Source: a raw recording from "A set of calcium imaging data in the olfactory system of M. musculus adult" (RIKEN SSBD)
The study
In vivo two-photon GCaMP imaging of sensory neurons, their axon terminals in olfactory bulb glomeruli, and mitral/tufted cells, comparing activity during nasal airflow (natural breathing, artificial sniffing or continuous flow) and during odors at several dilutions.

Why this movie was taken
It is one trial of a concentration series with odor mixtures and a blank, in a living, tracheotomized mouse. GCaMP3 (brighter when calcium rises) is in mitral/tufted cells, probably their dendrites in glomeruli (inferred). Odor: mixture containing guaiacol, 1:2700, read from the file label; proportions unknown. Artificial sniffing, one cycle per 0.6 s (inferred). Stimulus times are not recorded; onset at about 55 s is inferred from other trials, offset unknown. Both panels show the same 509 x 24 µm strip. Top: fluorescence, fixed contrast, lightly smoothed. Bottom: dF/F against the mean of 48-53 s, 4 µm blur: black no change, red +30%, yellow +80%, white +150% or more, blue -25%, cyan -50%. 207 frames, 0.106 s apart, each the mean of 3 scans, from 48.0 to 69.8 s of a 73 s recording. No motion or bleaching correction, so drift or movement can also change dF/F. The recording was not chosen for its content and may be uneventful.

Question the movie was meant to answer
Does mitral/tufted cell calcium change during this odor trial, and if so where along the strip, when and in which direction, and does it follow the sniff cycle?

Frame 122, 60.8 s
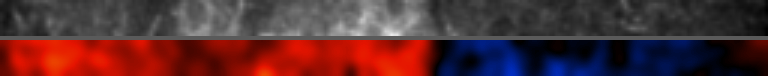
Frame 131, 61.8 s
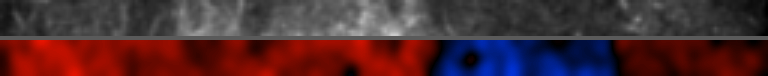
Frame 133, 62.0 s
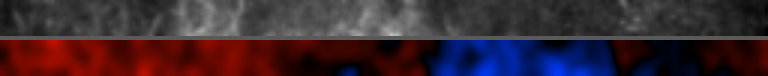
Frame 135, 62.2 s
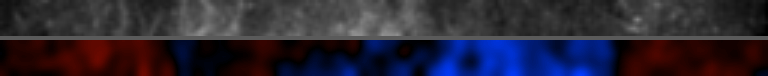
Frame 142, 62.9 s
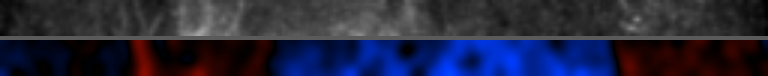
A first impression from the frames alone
Post-odor deficit appears only where a strong odor response and an airflow rhythm coincided. The far-end tufts were excited to about 80% for about 6 s, much like the central group, yet they return to baseline without a deficit (62.9-69.8 s). The outer dendrites have a clear sniff rhythm but almost no odor response, and show no deficit. The narrow compartment has the rhythm and a weaker response, and also shows no deficit just after odor. Only the first glomerulus and central group combined strong odor excitation with a clear pre-odor airflow swing, and only they fall 10-16% below baseline and lose their sniff response. Excitation size or duration alone therefore does not predict the deficit. A creative reading is that odor and airflow act through the same receptor neurons, so odor adaptation removes the resting airflow drive. Inhibition specific to these glomeruli would look similar. With five territories in one trial this is a pattern, not a proof.

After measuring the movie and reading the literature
Strong odors temporarily silence the resting airflow rhythm
In one mouse, patches of the olfactory bulb that pulse with every sniff of plain air went dim and nearly stopped pulsing for a few seconds after an odor excited them strongly (9 of 9 patch-trials, in three patches), while pulsing patches that were excited weakly or not at all kept pulsing (7 of 7).

What is untested comes first: no movie shows the airflow-off level or the receptor terminals, so the cause is inference. One test of a stronger claim failed. Among eight clearly rhythmic territory-trials that lost their rhythm, the depth of the deficit does not follow rhythm size (rho 0.12).

What is seen is firm within this one mouse and strip. Several territories pulse with plain air at about 1.67 Hz before odor. The reader noticed that afterwards only two of five, strongly excited and clearly pulsing, fall below baseline. That is correct in the main movie: central -10% and first -12% in display units. Over four odor movies the same holds. With strong response and clear rhythm, calcium fell in 9 of 9 territory-trials and the rhythm dropped in the same period. With clear rhythm and weak or no response, the rhythm stayed at 78% or more in 7 of 7, though one outer trial drifted down 8%. The far end, strongly excited with very little rhythm, fell in 1 of 4. These are repeated trials of five territories, grouped after seeing the data. The blank shows neither effect, and the outer dendrites keep pulsing in the same frames, against drift or failed airflow.

The decisive case is the narrow compartment. Its resting rhythm is similar in every trial. After guaiacol mixture, which excites it weakly, the rhythm stays. After acetophenone mixture, which excites it three to four times more, the rhythm falls to 4% and calcium drops by 29% in gray units, in all three thirds of the territory. This rests on one movie against three.

Lost airflow drive is the leading explanation at about 50%. The deficit is no deeper than removing a periodic drive could give with the observed decay, and central changes little across nine-fold dilution. Yet its odor response changed only 1.5-fold, narrow falls deeper than central at equal rhythm, and first varies two-fold at similar rhythm. Inhibition or cellular after-effects remain open. The first glomerulus begins to fall before odor ends and rebounds with concentration, so it probably involves more. A true odor-by-airflow interaction is not established: product and additive models fit equally.

The nearest paper opened, PMC4585128, reports habituation to a second odor through reduced peripheral input. PMC13116878 shows that airflow holds up resting calcium, and PMC7198493 that odor and airflow share a cascade. What may be new is a reduction of the resting airflow rhythm that depends on the preceding odor. The probable source paper could not be opened and may plot it.

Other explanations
Inhibition within or between glomeruli (about 30%): fits the odor specificity and the deeper narrow deficit. Against: nothing decisive; complete silencing would look like lost drive.

After-hyperpolarisation or calcium-dependent potassium current in the mitral/tufted cells (about 25%, overlapping): fits the narrow switch, where the strongest sustained response (+155%) gives the deepest deficit. Against: depth does not follow odor response across the 8 cases (rho -0.12), and far has large responses with little deficit.

A true odor-by-airflow interaction (the reader's form): the counts fit it (9 of 9 with both, against 2 of 11 with one or neither beyond -0.05), but product and additive models both give R2 0.59; leaving a territory out, 0.46 v 0.24; the model with all terms fails (-2.05). Five territories cannot decide.

Separate process in the first glomerulus (about 60% for that territory): fall begins during odor; rebound at 65-67 s is +3%, +18%, +29% at 1:8100, 1:2700, 1:900, and -7% with acetophenone. Residual odor is a guess.

Motion, focus or bleaching (under 5%), airflow failure (under 3%): outer dendrites keep at least 0.86 of their rhythm in the same frames; y drift none, x at most 0.65 enlarged px.

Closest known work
Nearest opened: PMC4585128 (by keyword; abstract), habituation of mitral/tufted glomerular responses after 30 s odor, attributed to reduced peripheral input. Same: prior odor lowers later glomerular output. Differs: tests a second odor response. Left as new: the resting airflow rhythm itself is reduced, and in one territory this depends on which odor mixture came before.

PMC7198493 (opened): shared cAMP cascade for odor and mechanical stimuli; neurons lacking olfactory marker protein are silenced by repeated stimuli. Differs: mutant epithelium; no post-odor airflow test in the passages read.

PMC13116878 (opened): nostril plugging lowers basal glomerular calcium. Differs: no short odor followed by rhythm loss in the passages read.

PMC7378796 (opened): sniff-locking in receptor, mitral and tufted cells. No post-odor loss in the passages read.

PMC6597857 (opened): artificial inhalation; odor and clean-air suppression. No post-odor loss of air rhythm in the passages read.

PMC3027679 (opened): airflow-driven patterning in mitral/tufted cells.

PMC6397952, PMC3610170 and PMC4672005, opened: concentration-change coding and adaptation during odor.

PMC3761593 (odor afterimage, PNAS 2013): not open; its title says representations persist after odor, so it could be relevant.

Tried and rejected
Deficit depth set by the size of the lost rhythm: rho 0.74 over 12 cases comes from including far; without far 0.12 (8 cases). Dropped.

A fixed floor proved by central's constancy: dropped, range of odor response too small.

Deficit proportional to odor response alone: R2 0.32. Product better than additive model: not shown.

Drift, saturation and focus: rejected. Airflow failure: rejected by the outer dendrites.

Far end without rhythm: rejected; but its rhythm is near noise: pre-odor 1.8 s windows fall to 0.48-0.74 of average by chance and blank windows to 0.36, so its loss (0.19-0.42) is only suggestive.

Uniform far end: thirds differ with guaiacol 1:2700, -0.08, -0.03, +0.03, so part of it may have a small deficit.

Deficit below the sniff trough as proof of inhibition: rejected by the filter estimate. Narrow time constants with guaiacol: unusable.

Could display or excerpting produce it? Three-scan averaging leaves 5.7 samples per sniff and attenuates all times equally. The offset scales a territory's rhythm and deficit together, so it cannot create rhythm loss, but it distorts comparison between territories. Contrast may differ between movies. The 48-53 s baseline is short; slow drift of 3-5% in the blank was subtracted. The excerpt ends at 69.8 s, before full recovery of central in some trials. Outer at 1:8100 and at 1:900 (+0.13 gray in odor trial) shows slow shifts of unknown cause.

